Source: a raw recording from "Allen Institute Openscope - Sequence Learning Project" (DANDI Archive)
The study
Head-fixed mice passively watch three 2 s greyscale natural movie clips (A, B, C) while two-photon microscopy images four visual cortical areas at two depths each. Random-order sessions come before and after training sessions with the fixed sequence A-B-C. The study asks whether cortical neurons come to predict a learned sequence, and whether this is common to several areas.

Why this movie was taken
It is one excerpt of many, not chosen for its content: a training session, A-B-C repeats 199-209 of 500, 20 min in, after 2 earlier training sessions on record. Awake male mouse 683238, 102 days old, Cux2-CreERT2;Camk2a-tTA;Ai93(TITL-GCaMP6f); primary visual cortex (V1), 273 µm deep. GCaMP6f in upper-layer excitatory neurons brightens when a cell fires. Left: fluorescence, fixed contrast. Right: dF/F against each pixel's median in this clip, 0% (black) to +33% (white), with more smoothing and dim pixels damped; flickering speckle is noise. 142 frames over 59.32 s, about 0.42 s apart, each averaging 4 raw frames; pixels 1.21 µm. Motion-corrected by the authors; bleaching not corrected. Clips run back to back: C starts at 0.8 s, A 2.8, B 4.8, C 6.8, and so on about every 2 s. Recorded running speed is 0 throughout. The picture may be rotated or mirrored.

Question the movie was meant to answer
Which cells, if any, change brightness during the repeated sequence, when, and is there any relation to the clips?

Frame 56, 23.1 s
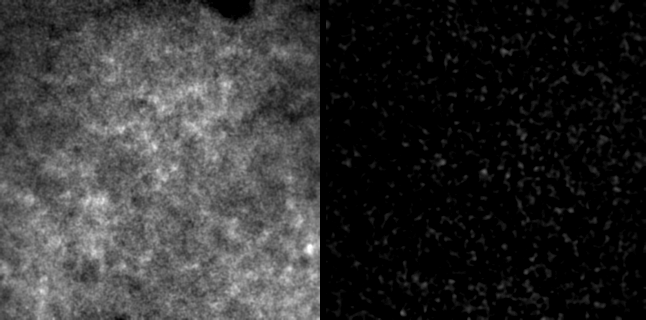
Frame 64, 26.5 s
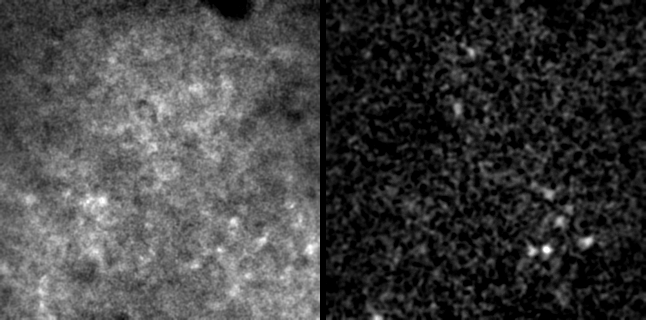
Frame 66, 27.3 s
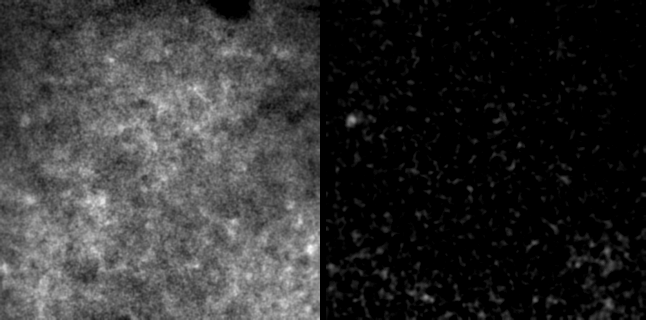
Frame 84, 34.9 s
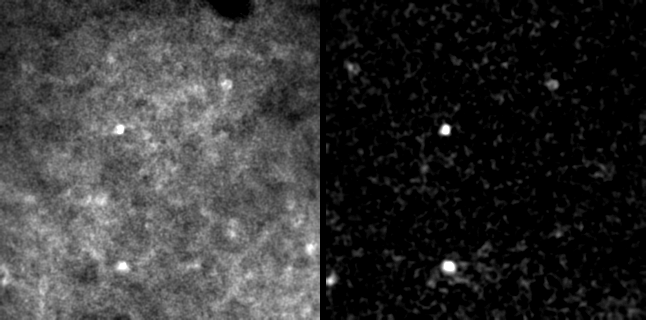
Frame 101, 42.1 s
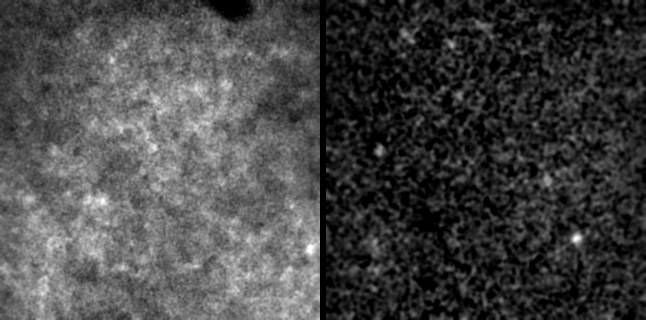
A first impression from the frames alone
A strongly driven neuron switches its late-A response on for five cycles, then off, and fires once in C. The frames and notes show this soma saturating late in A in five successive cycles (16.4-40.4 s). It shows no clear late-A response before that run or in the later A clips that were checked. It then saturates once about 0.8 s into C (49.6 s). If five hits were placed at random among ten cycles, an unbroken run would arise in 6 of 252 arrangements (2.4%), although this cell was picked after the fact. Independent trial-to-trial gain would scatter the misses, so the block suggests a slow state of this cell. Possible causes are synaptic or excitability change, adaptation, or slow modulation. Other neurons, such as the lower-edge A cell, kept responding after it stopped, so a loss of visual drive across the field is unlikely.

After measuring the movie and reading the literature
Neuron answers five movie repeats, then goes silent
One nerve cell in a mouse's visual cortex flashed late in the same film clip on five repeats in a row, but not on the two before or the three after, and among seven clip-locked cells one such streak is no more than chance could give.

First, what could not be tested: the file holds 10 of 500 cycles and no eye or pupil record, so the cause of this response pattern is open.

The observation holds. One V1 soma (P), one of seven clip-locked cells in the field, flashes about 1.2-1.6 s into clip A in five successive cycles (dF/F 23-33%, z 7.5-10.8). In the other five A clips it stays below z 2, and the sequence 0011111000 is the same at four detection thresholds. It also fires in 1 of 10 C clips, at 49.6 s. The nearest active neighbour is a distinct cell. The image plane and baseline are stable throughout and around the run edges. Averaging, smoothing and contrast act equally on every cycle and cannot make the block; a short excerpt can make a chance run look like a state.

The late-A drive is real: seven locked cells against one expected. That the block marks a slow state of this cell is not shown. Its own p is 0.04, and 0.12 after allowing for the seven cells. Pooled over cells, the deficit of switches is p 0.05 at one threshold and 0.12-0.46 at the others. In two other training movies pooled p is 0.73 and 0.46, although one PM cell is blocky at a strict threshold, and in the random-order movie 0 of 3 cells with misses are clustered. Simulation shows that the pooled test would find 30 s states if all seven cells had them, but it cannot exclude one or two such cells.

One supporting argument needs correcting. The lower-edge A cell gave 34-55% in clips 1-4, 8-16% in clips 5-8, then 30% and 19%, so it did not simply keep responding. Its change is graded, and unrelated to P's (r -0.02). Activity of the other cells in A does not differ between run and non-run clips (p 0.72). This speaks against a common gain step, and leaves gaze or arousal acting unequally as a possibility. Against the chance reading stand the near-zero misses of P and the autocorrelated amplitudes of the lower-edge cell (p 0.043; seven cells p 0.075).

I hold chance clustering of unreliable responses most likely (62%), uneven slow modulation next (23%), a private synaptic or intrinsic state 12%, artefact 3%. An A-to-C shift rests on one event.

The background is in print: precisely timed movie episodes with variable gain (PMC8397750), within-session drift to a repeated sequence (PMC10849505), pupil-linked similarity of repeats (PMC9481246). I found no paper from this dataset.

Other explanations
(1) Slow modulation of drive by gaze, pupil or arousal, acting differently on different A cells (about 23%). For: E also changes gain over tens of seconds; such modulation is documented; lag-1 population similarity p 0.026 and 0.031 in the PM and LM movies. Against: in this movie it is p 0.19; A-window activity of all other ROIs does not differ between run and non-run clips (2.43 against 2.19, p 0.72); P and E amplitudes are uncorrelated (r -0.02). Decisive test, eye and pupil, cannot be run: not in the file. Running is 0. (2) A slow synaptic or intrinsic state private to P (about 12%). For: P-E independence and the unchanged population; in vitro precedent; the C event shows P can still fire. Against: family-wise p 0.12, one cell, ten cycles, no causal measurement. (3) Imaging artefact (about 3%): drift, focus, bleaching and clipping checks are all negative. (4) Transfer of the response from A to C: 1 of 10 C clips, not supported.

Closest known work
Nearest: PMC8397750 (opened, passages): V1 L2/3 responses to repeated natural movies are sparse, precisely timed episodes with variable gain and high trial-to-trial variability; same kind of late-clip episode; it compares within-week trials with weeks, and the passages read do not describe runs of hits and misses. Left as new: only a possible 30 s on-epoch in 1 cell, not established. PMC10849505 (opened): L2/3 V1, fixed visual sequence repeated; population vectors for the same element lose similarity with trial distance over 30 min; population level, gratings. PMC9481246 (opened): similarity between movie repeats in mouse V1 falls with pupil change; supports rival 1. PMC6458908 (opened): infraslow rate changes of single mouse prefrontal neurons, tied to arousal; no stimulus repeats. PMC4077315 (opened): long-memory single-neuron response fluctuations from synaptic dynamics, in vitro. PMC8397766 (opened): drift across sessions to movies; pupil moderately correlates with movie gain. PMC9731438 (opened): geometry of drift between sessions.

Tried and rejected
Tests that could not be run: all 500 cycles, eye position, pupil. Neighbour mix-up: rejected. Drift, focus, baseline loss: none found; the same traces detect 207 onsets in 225 candidate ROIs, some of which are not somata. Clipping affects hits only. Field-wide gain step: none (p 0.72). P and E as opposed or shared: r -0.02. Two-cell block argument: weakened, because E is blocky only at z>5. Processing: averaging 4 raw frames, smoothing and the fixed contrast act equally in every cycle and could not remove only some responses; the per-clip median sets a baseline and does not vary in time; the excerpt of 10 of 500 cycles could by itself make a chance run look like a state. The null in the locking test is uniform event times. Checks failed (16 after the main-movie part) and were rerun.

